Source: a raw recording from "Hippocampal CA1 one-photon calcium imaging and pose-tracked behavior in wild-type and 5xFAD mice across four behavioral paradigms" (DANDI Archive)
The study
A collection of 201 sessions from 47 mice in three open-field paradigms and a contextual fear task, some with saline or MK-801, meant for asking how CA1 cells represent place, movement, objects and context across days, genotypes and treatments.

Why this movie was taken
It is one routine session, not chosen for what it shows. A wild-type male (H26, 8 months) freely explores a 44 x 44 cm arena with four fixed objects, day 4 of 4. Dorsal CA1 is filmed through a GRIN lens with a head-mounted miniscope; GCaMP6s brightens as calcium rises in active neurons. Left: fluorescence, fixed contrast. Right: local dF/F above each pixel's 30th percentile, diffuse background removed, black 0 to white +45.5%; field-wide changes show only on the left. The clip covers 59.52 s from 161 s into the session, 169 frames about 0.35 s apart, each averaging 7 raw frames; 2.53 µm per pixel. Rigid motion correction; lossy compression leaves blocky texture. Scored behaviour: in a corner, about 0-1 cm/s, until about 16 s (motionless 8.4-9.7 s); then intermittent movement up to 13 cm/s along walls and corners; rearing 57.6-58.6 s; centre from 59.1 s. No object contact is listed.

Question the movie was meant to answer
Which local signals change, where and when, and does any change accompany the mouse's movement or position?

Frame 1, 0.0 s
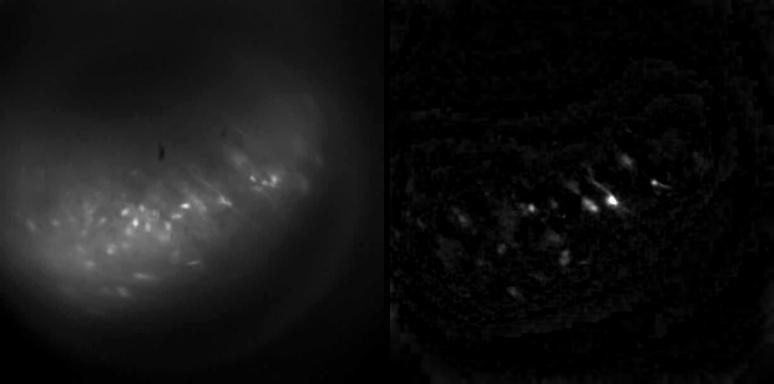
Dorsal CA1 is a thin sheet of pyramidal neurons, with apical dendrites receiving CA3 and entorhinal input and local interneurons limiting how many cells fire together. Spikes, especially bursts, open voltage-gated calcium channels, and GCaMP6s converts the calcium entry into light that outlasts the spikes by a second or more. A bright cell has therefore fired recently, not necessarily at this instant. In other work many of these cells fire at particular places during running, while at rest they join brief ripple-associated bursts; here the test is whether activity follows this mouse's movement or position.

The mouse is now nearly still in a corner, and activity is sparse. Many somata glow in the raw view along an oblique band, probably the cell layer, but only a handful exceed their own baseline, so much of that glow is resting indicator fluorescence or steady activity. The strongest responder has calcium raised in its soma and in a process roughly 100 µm long, probably its apical dendrite, consistent with spikes spreading back into it. A neighbour is moderately active, and a smaller cell farther along the band also shows a short process. One frame cannot tell whether these signals are rising or decaying, or whether they relate to the corner or to rest.

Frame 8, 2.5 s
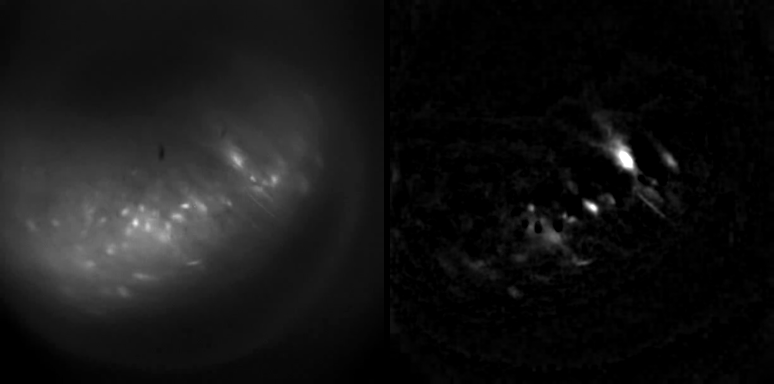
Activity passes from one small group of cells to another while the mouse stays nearly still in its corner, so locomotion did not trigger this change. The strongest cell in the first frame was already past its peak: its soma and process fade over about two seconds, as expected when spiking slows and calcium is cleared. Between 1.8 and 2.1 s a cell farther along the band rises abruptly and by 2.5 s is the brightest here, probably after a burst. Its neighbour on the far side and the moderately active cell from the first frame rise at about the same time, which could reflect shared input such as a ripple, though frames this far apart cannot show that.

Fine straight processes light up on the side opposite the first cell's process, so calling that one apical was premature. A diffuse glow among the crowded somata probably comes from out-of-focus cells or neuropil. The dark pits within it sit on individual bright somata, which stay near or below their own baseline while the glow around them rises; these cells are comparatively quiet at rest rather than erased by background removal.

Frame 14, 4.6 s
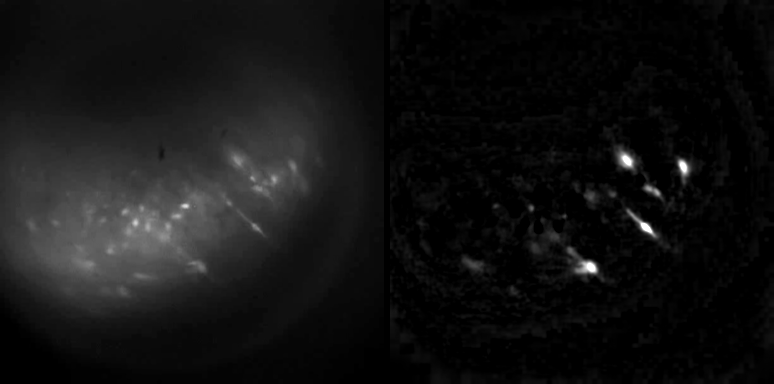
Three more neurons become active almost together while the mouse stays nearly still in its corner, so this change does not follow locomotion. A spindle-shaped cell with a straight process and a cell at the far end of the band begin to rise by 4.3 s and are bright by 4.6 s. A third cell, with short processes fanning from its soma, appears only in that last step. The far cell is offset from the neighbour that rose earlier and faded by about 3.5 s, so it is probably a different neuron. Such close onsets could reflect shared excitation, perhaps a ripple, or chance. The spindle-shaped and branching cells lie along the margin of the crowded somata, so they may be interneurons, but shape alone cannot settle that.

The earlier strong cell is recovering: its processes largely fade by 3.9 s while its soma stays bright. Thin dendrites, with more membrane per volume, probably clear calcium sooner, though display saturation may hide the soma's early decline.

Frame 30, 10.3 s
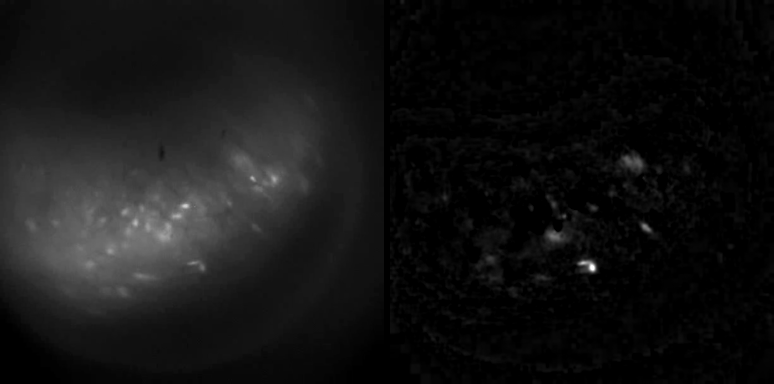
The branching cell fires hardest in this interval, while the rest of the visible population quietens. Its calcium climbs beyond the 4.6 s level to a broad peak at 5.7-6.4 s, too long for a single spike, so it probably sustained a train or repeated bursts. At the peak, several processes fan over 100 µm from the soma, so the "short" processes noted earlier were only the beginning of their filling. They fade by 8.5 s while the soma remains bright. The spread suits a multipolar interneuron, but a pyramidal basal arbor could look similar.

The spindle-shaped and far cells decay by about 8.5 s, so similar onsets did not mean similar durations. A cell between the strong and far cells peaks near 6.4 s, and the moderately active cell of the first frames probably lights again near 8.5 s. The quieting also reaches the steadily glowing somata: several mid-band ones have lost about a quarter to two fifths of their contrast since the start, so their background firing is probably falling as the mouse rests, though slow bleaching could contribute. This decline began before the motionless bout. The spindle-shaped cell weakly reactivates by 10.3 s.

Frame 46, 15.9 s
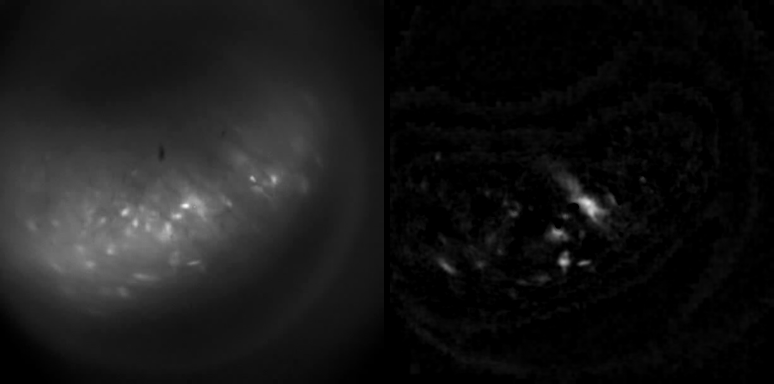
A brief lull gives way to a widespread burst of activity while the mouse is still in its corner, about three seconds before it leaves rest. The branching cell's soma fades by 12.0 s, but a short element beside it persists and may belong to another cell. A neighbour about 70 µm away rises at 12.0 s and is saturated by 12.4 s. By 13.1 s a bipolar cell fills processes on both sides of its soma, and an elongated cell nearly 400 µm from it is bright. Such separation argues against spread from cell to cell; shared input, perhaps a ripple, is plausible but untested.

More cells join by 13.8 s, one with a thin, winding dendrite that soon fades. At 14.2 s the spindle-shaped cell lights again, and at 14.9 s so does the cell that was strongest in the first frame. By 15.9 s a broad, soft streak replaces the sharp bipolar cell, probably an out-of-focus cell and its dendrites. At the same moment, just as movement begins, two mid-band somata start to brighten in the raw view and fluorescence rises across the field. The field-wide rise includes the dark margins, so stray light may explain part of it.

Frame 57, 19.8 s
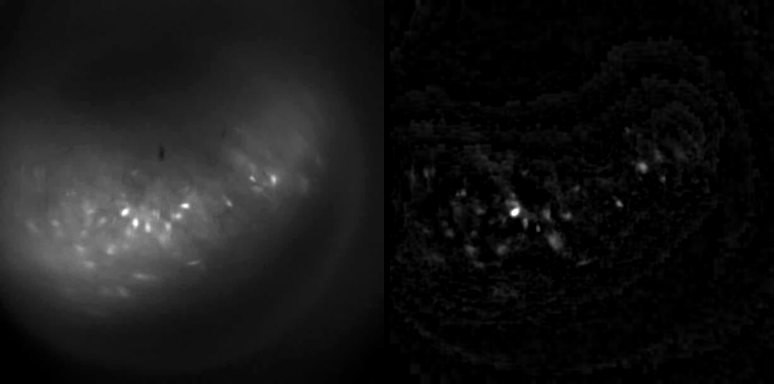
As the mouse leaves rest, CA1 changes state: the burst begun in the corner dies away while many steadily visible somata gain calcium together. By 17.7-19.8 s, 15 of 63 resolved somata stand clearly brighter against their surroundings than at 12-14 s, and only 2 are dimmer. Their onsets are staggered, with one mid-band cell half-risen by 16.3 s, others by about 17-18 s and another only starting near 19 s. Their widths stay near 15 µm, so staggered firing explains this better than a focus shift. The first of them grows from a faint partial ring at 15.9 s to a saturated soma.

Sustained rises with locomotion suit interneurons, most of which fire more during movement in CA1 (PMC10808551), but pyramidal cells or arousal could also contribute, and this is one transition. The rise begins before the mouse leaves its corner at 17.9 s, so it follows movement rather than a new place.

Meanwhile the broad streak is nearly gone by 18.4 s. At the far end, a cell's straight process, roughly 150 µm long, shows faintly at 17.0-17.4 s and is gone by 17.7 s, its soma fading soon after, fitting a short burst.

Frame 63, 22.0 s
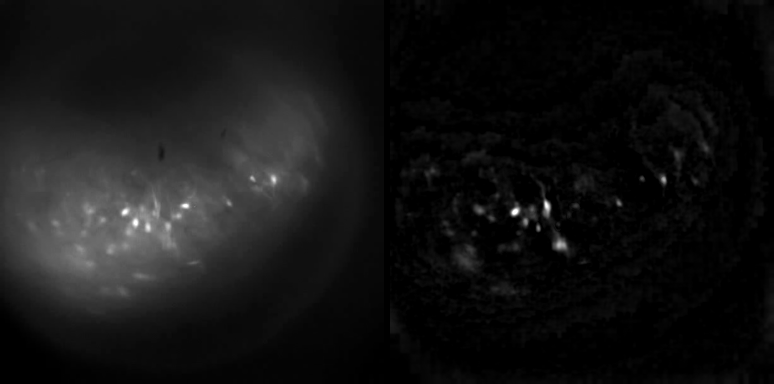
One mid-band neuron fires a strong, abrupt burst about half a second after the mouse enters a corner (20.7 s), with running speed averaging 8 cm/s. Its soma is only a faint elongated glow through 20.9 s, then by 21.3 s calcium fills it and a forked process reaching about 100 µm. The raw fluorescence shows this process too, so background removal did not create it. One fork is nearly gone by 21.6 s and the other is dimming by 22.0 s, while the soma stays bright, the same dendrite-first recovery seen in earlier cells.

A second cell, roughly 100 µm away, rises at 21.6 s and is brighter at 22.0 s, with a faint process running toward the first. The delay could reflect sequential place-related firing or chance; the apparent link may be dendrites overlapping in depth, and does not show a synapse. The somata that rose at movement onset stay bright, and several still climb, so that change outlasts the onset itself. A single corner entry cannot assign either burst to a place.

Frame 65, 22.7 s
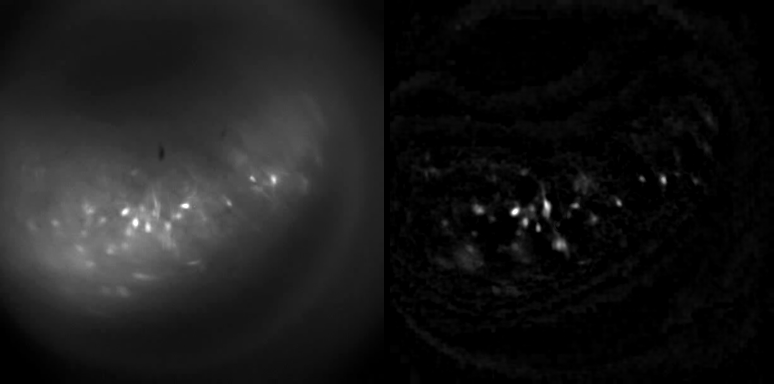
The two recent bursts are now subsiding, with little new firing. The forked cell's remaining process dims further while its soma stays lit, and the second cell, still bright at 22.3 s, has begun to fade by 22.7 s, so its burst was brief. The long-responding cell stays bright. A small neuron about 140 µm from the forked cell, farther along the band, rises weakly at 22.3 s and persists, while a soft patch near the second cell appears only by 22.7 s and probably lies out of focus. The active set therefore shifts cell by cell during this period of intermittent movement, with no sign of one shared burst.

The raw fluorescence also rises across the field, including the dark margins where no cells are resolved. Scattered neuropil light could contribute, but that reach makes changing illumination or stray light at least as likely, so it is not evidence of population-wide firing or a movement response.

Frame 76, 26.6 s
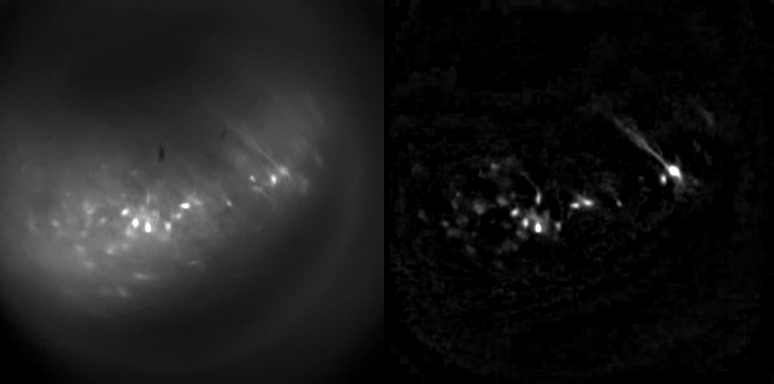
The active set turns over again as the mouse runs along the wall at about 7-11 cm/s, ending with the strongest dendritic event in this stretch. The forked and second cells fade almost completely by about 24.8 s. The long-responding cell dims until then but has partly recovered by 26.6 s, so its firing is fluctuating rather than ending. A neighbouring mid-band soma, building since about 18-19 s, stands out sharply by 24.8 s and stays near saturation through 26.6 s, suggesting repeated spiking; a diffuse glow around it adds to the apparent jump. A neuron roughly 140 µm away starts faintly at 24.8 s and jumps by 25.9 s, filling short processes; it lies where the broad streak peaked at movement onset.

Between 25.9 and 26.6 s, a far-end neuron fills its soma and a straight process over 200 µm long, visible in raw fluorescence too. Calcium this far out probably reflects a strong burst backpropagating into an apical-type dendrite, perhaps with dendritic spikes. Its soma lies about 80 µm from the one lit at 17.4 s, so it is a different cell. Staggered onsets along one wall run could suit successive place fields, but one pass cannot establish them.

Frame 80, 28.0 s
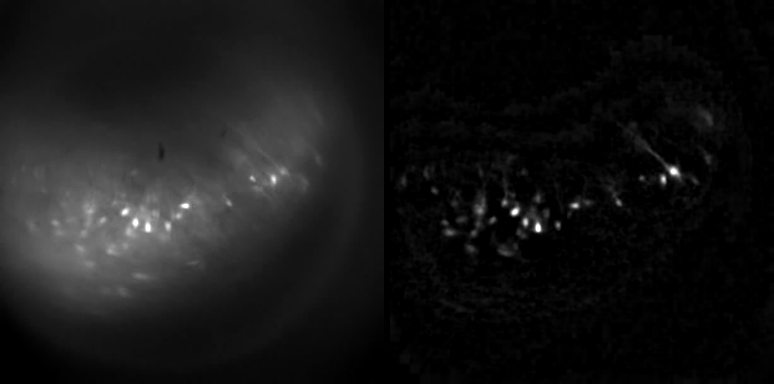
The far-end neuron is recovering, with little sign of renewed firing, while weaker responses begin elsewhere as the mouse slows and reaches a corner at 27.3 s. At 26.6 s calcium fills two strands more than 200 µm out. The outer part then dims steadily, and by 28.0 s only about 100 µm next to the soma is distinct. Here the faint outer strands lose calcium at about the same fractional rate as the soma, so they probably disappear first because they received less, not because they cleared faster. The process outlasts the brief 17.4 s event, suggesting a larger or longer burst; its soma remains bright.

A mid-band spindle-shaped cell loses its dendritic signal by 26.9 s and its soma soon dims. Farther along, a cell brightens at 27.3 s with a diffuse plume that narrows by 28.0 s, probably a dendrite partly out of focus. The long-responding cell brightens again to near saturation by 28.0 s, and the saturated mid-band cell stays lit.

Several small cells at the crowded end stand out by 28.0 s as the raw background falls. Some may be newly active, but a background change could also reveal them, so this is not yet a population burst.

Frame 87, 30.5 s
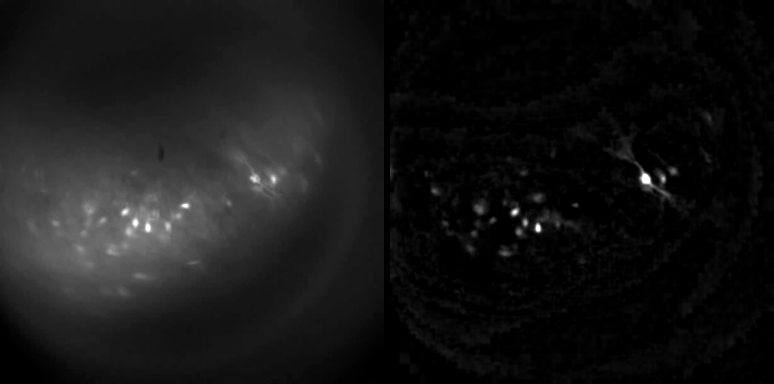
Three neighbouring far-end neurons, the first already recovering, fire strongly one after another as the mouse slows to about 1-3 cm/s in a corner, each within about 80 µm of the others. The first keeps recovering, its process losing contrast after 28.3 s. Its immediate neighbour jumps at 28.7 s as a soft, elongated soma, probably slightly out of focus, and has dimmed markedly by 29.8 s. The third, weakly lit until then, bursts between 29.8 and 30.1 s, saturating its soma and filling dendrites on both sides: one trunk that forks by about 150 µm, and finer branches opposite. This two-sided filling suits a pyramidal cell with apical and basal arbors, visible in raw fluorescence too.

Faster running cannot explain the last two bursts. Shared input in the corner, including a ripple during the pause, place-related drive or chance could; CA1 pyramidal cells excite each other only sparsely, so direct relay is unlikely.

At the crowded end, an elongated cell peaks near 28.7 s and fades, as do many of the small cells, so no population burst develops. The saturated mid-band cell persists.

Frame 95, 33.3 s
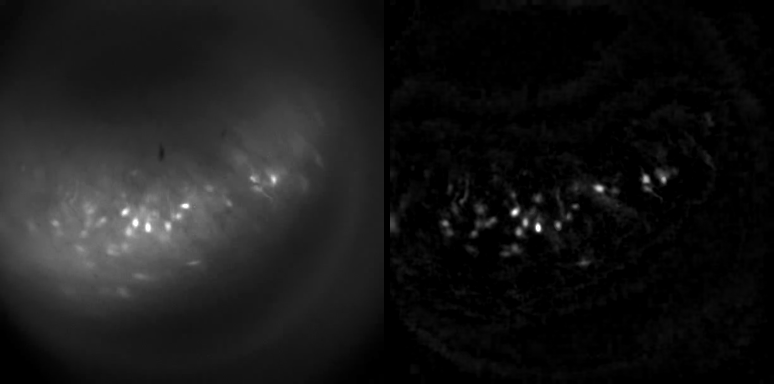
The far-end cluster peaks and subsides while the mouse is almost still in its corner, and new responses start along the band as it begins moving again after about 32 s. The third cell's forked trunk loses its outer plume by 31.5 s and is nearly gone by 33.3 s, again dimming farther out first. By 30.8 s a compact bright spot, possibly a second soma, lies just beside that cell and carries a process of its own, so the earlier "two-sided filling" may combine two neurons and is weaker evidence for one pyramidal cell. A neighbour about 50 µm away bursts by 31.5 s and fades by 32.9 s.

The elongated cell at the crowded end fires again near 31.5 s, in the same outline as at 28.7 s, so one cell gave two bursts within a single corner stay. A straight process appears mid-band, and by 31.9 s a soma lights in line with it; whether they belong together is unclear. A cell between mid-band and the far end rises at 32.9-33.3 s.

Curved processes and small somata emerge at the crowded end from 32.9 s, which could reflect weak firing or the rising background.

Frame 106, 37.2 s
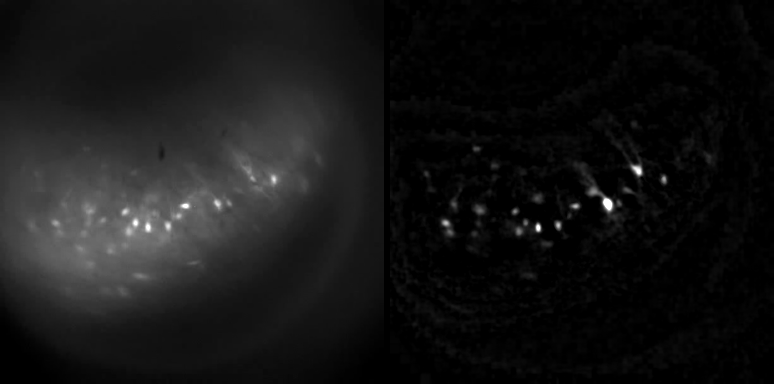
Activity moves from the middle of the band toward the far end as the mouse leaves its corner and follows the wall from 34.8 s, ending in two strong bursts with dendritic calcium. The mid-band soma in line with the straight process brightens from 34.7 to 35.8 s while the process stays lit, so they now look like one neuron. A close neighbour rises with it and is fading by 36.5 s.

Farther along, a small elongated cell appears at 35.4 s and a separate neighbour at 35.8 s. By 36.5 s that neighbour is saturated, with a dendrite over 150 µm long and a fainter thread on the opposite side, perhaps basal dendrite or axon. The thread is gone by 37.2 s, but the soma stays bright. A far-end neuron about 110 µm away then fires, filling two strands, probably apical-type. Its strands resemble those seen at 26.6 s, but its soma lies about 90 µm from that cell, so this is a different neuron, not a repeat. Both fired while the mouse was by a wall, yet one event each cannot show tuning.

The curved processes at the crowded end fade by 34.7 s, so no population burst followed.

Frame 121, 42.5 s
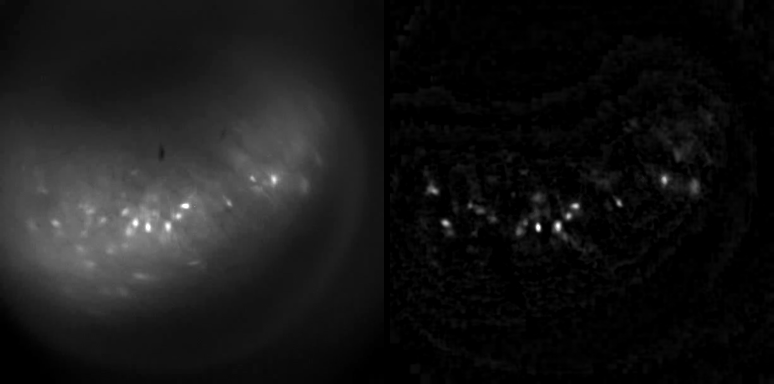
The two strong bursts subside at different rates and little replaces them while the mouse slows to about 1-3 cm/s along the wall. The saturated neuron loses most of its dendritic signal by 38.3 s and its soma dims by 39.7 s. The far-end neuron keeps two strands visible through 39.0 s, so it probably fired longer or again, before both strands and soma fade by 40.7 s. The long-responding cell, bright since movement onset, also falls by about half between 35 and 40 s.

Near mid-band, a soft patch peaks at 39.0 s and fades, probably cells out of focus. A spindle-shaped cell with a process then flares at 40.7 s. By 42.5 s, as speed picks up, three somata within about 70 µm are lit, one with fine processes that could be basal dendrites. A far-end soma and a softer neighbour strengthen from 39.7 to 40.7 s.

Most somata that rose at movement onset, including the long-lit cell, stay raised through this slow stretch. They therefore follow the change from rest to exploration more than moment-to-moment speed, and brief place-field firing is an unlikely explanation. The diffuse far-end glow at 42.5 s follows a field-wide rise from 41.5 s, so it may be background.

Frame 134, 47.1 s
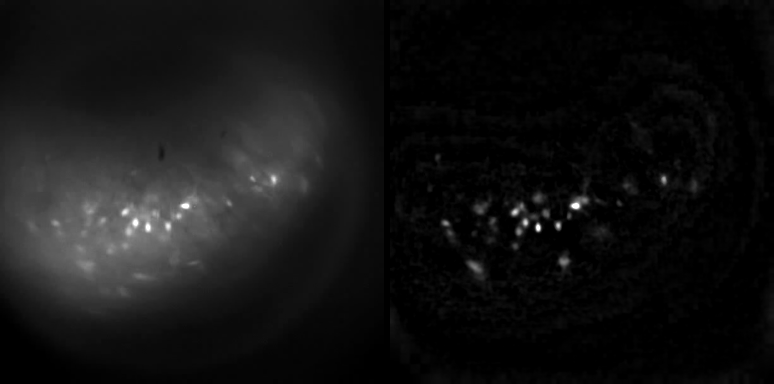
Mid-band and far-end neurons fire almost together in a corner entered at 42.6 s, then activity passes to other cells as the mouse runs along the wall, averaging up to 13 cm/s. By 43.2 s calcium fills a broad dendritic plume nearly 200 µm long, visible in raw fluorescence too, and a beaded streak lights on the opposite side of the crowded somata. The plume's base lies within one soma width of the forked cell that burst at 21.3 s, also about half a second after corner entry, so this may be one neuron firing on a second visit; which corner is unknown. A far-end neuron hundreds of microns away rises with it, close to the third cell of the 30 s cluster.

The plume shortens from its outer end and is almost gone by 45.7 s. The streak resolves into separate somata that stay lit.

A star-shaped cell bursts at 43.9-44.6 s, with the same outline as the one that fired at 12.4 s during rest, so its firing needs neither rest nor running. By 45.0 s a mid-band cell fills two diverging branches, which largely fade by 47.1 s; its immediate neighbour becomes a second near-saturated soma beside the long-lit cell.

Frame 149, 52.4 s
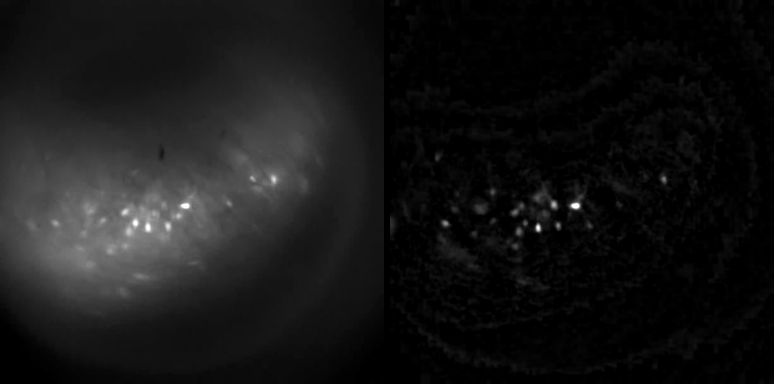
A far-end neuron fires a strong burst by 48.5 s, just after the mouse enters a corner (48.0 s) and slows to about 2 cm/s; weaker activity then returns to mid-band. By 48.9 s calcium fills its soma and processes on both sides, together about 250 µm long and visible in raw fluorescence; this could be one cell's apical and basal dendrites or overlapping cells. It lies within about 10 µm of the far-end cells lit near 30 and 43.5 s, both also in a corner, so one corner-related neuron is possible. The ends dim by 49.6 s and the soma has nearly faded by 51.7 s.

The spindle-shaped cell from 4.6 s, about 130 µm away, lights at 48.9 s and again by 51.4 s. All five of its activations so far came in a corner at 2 cm/s or less, a candidate link with rest or place, though three belong to the first long rest.

Mid-band, a soma and slender dendrite light by 50.7 s, about 60 µm from the nearer of two saturated somata. Both persist, and most of the movement-onset group stays raised, so this pause does not restore the resting state. The late diffuse glow may be background.

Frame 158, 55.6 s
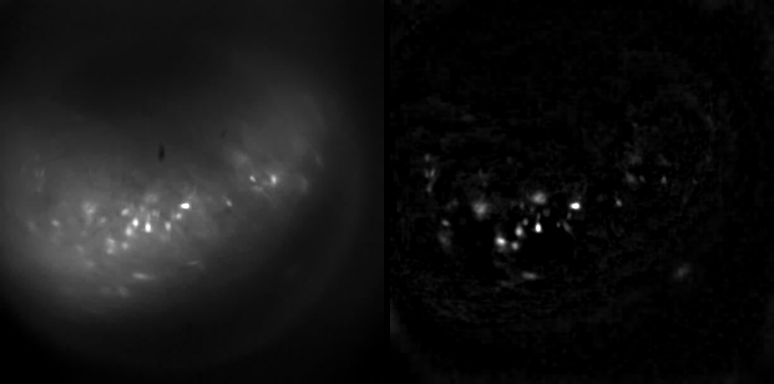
Neurons scattered across the field fire almost together just after the mouse leaves its corner (52.3 s) and speeds up along the wall to about 9-10 cm/s; most then recover as a different cell takes over. By 52.8-53.1 s calcium rises mid-band, in a hooked process beside the crowded somata, in an elongated margin cell, at the far end, and in a soft isolated patch about 390 µm from the margin cell, probably an out-of-focus neuron. That separation again favours shared input or chance over local spread. The raw background also rises briefly, but it cannot explain such discrete signals. This burst coincides with running onset, as the soma rise at 16 s did, but involves largely different cells.

The margin cell saturates by 53.5 s, and a far-end cell fills a process roughly 140 µm long by 53.9 s. Between them, a straight process nearly 200 µm long lights beside two somata; it probably belongs to the one in line with it, which outlasts both the process and its rounder neighbour. Most of these signals dim by 55.3 s, when a new soma beside the cluster rises. Both saturated mid-band cells persist. This burst precedes the scored rearing by over four seconds, so rearing did not trigger it.

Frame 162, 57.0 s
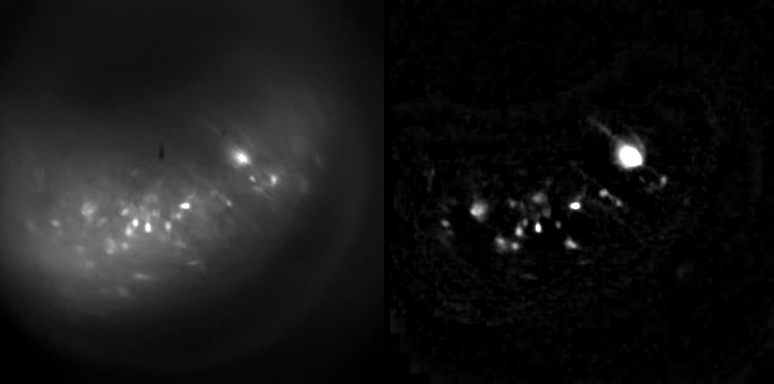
A far-end neuron fires one of the strongest bursts in the clip as the mouse slows by the wall, at least 1.6 s before the scored rear. Absent at 55.6 s, its calcium signal is bright by 56.0 s and saturates by 56.3 s, when a process reaches about 150 µm, probably apical-type dendrite. Raw fluorescence confirms both. The soma stays saturated to 57.0 s, so repeated spiking is likely, though slow indicator decay contributes. Its apparent width, far beyond a single CA1 soma, probably reflects blur and saturation. It lies about 15 µm from the cell that burst at 2.5 s in the corner, so it may be the same neuron or a close neighbour; if the same, neither the rear nor this wall is required.

A triangular mid-band cell about 230 µm away rises at the same time, peaks near 56.3-56.7 s and begins to dim; two small neighbours between them also rise and persist. Shared input or overlapping place tuning could explain this. Firing linked to preparing the rear or to the mouse's location is possible, but one pairing cannot establish it. Meanwhile the margin cell and isolated soft patch fade.

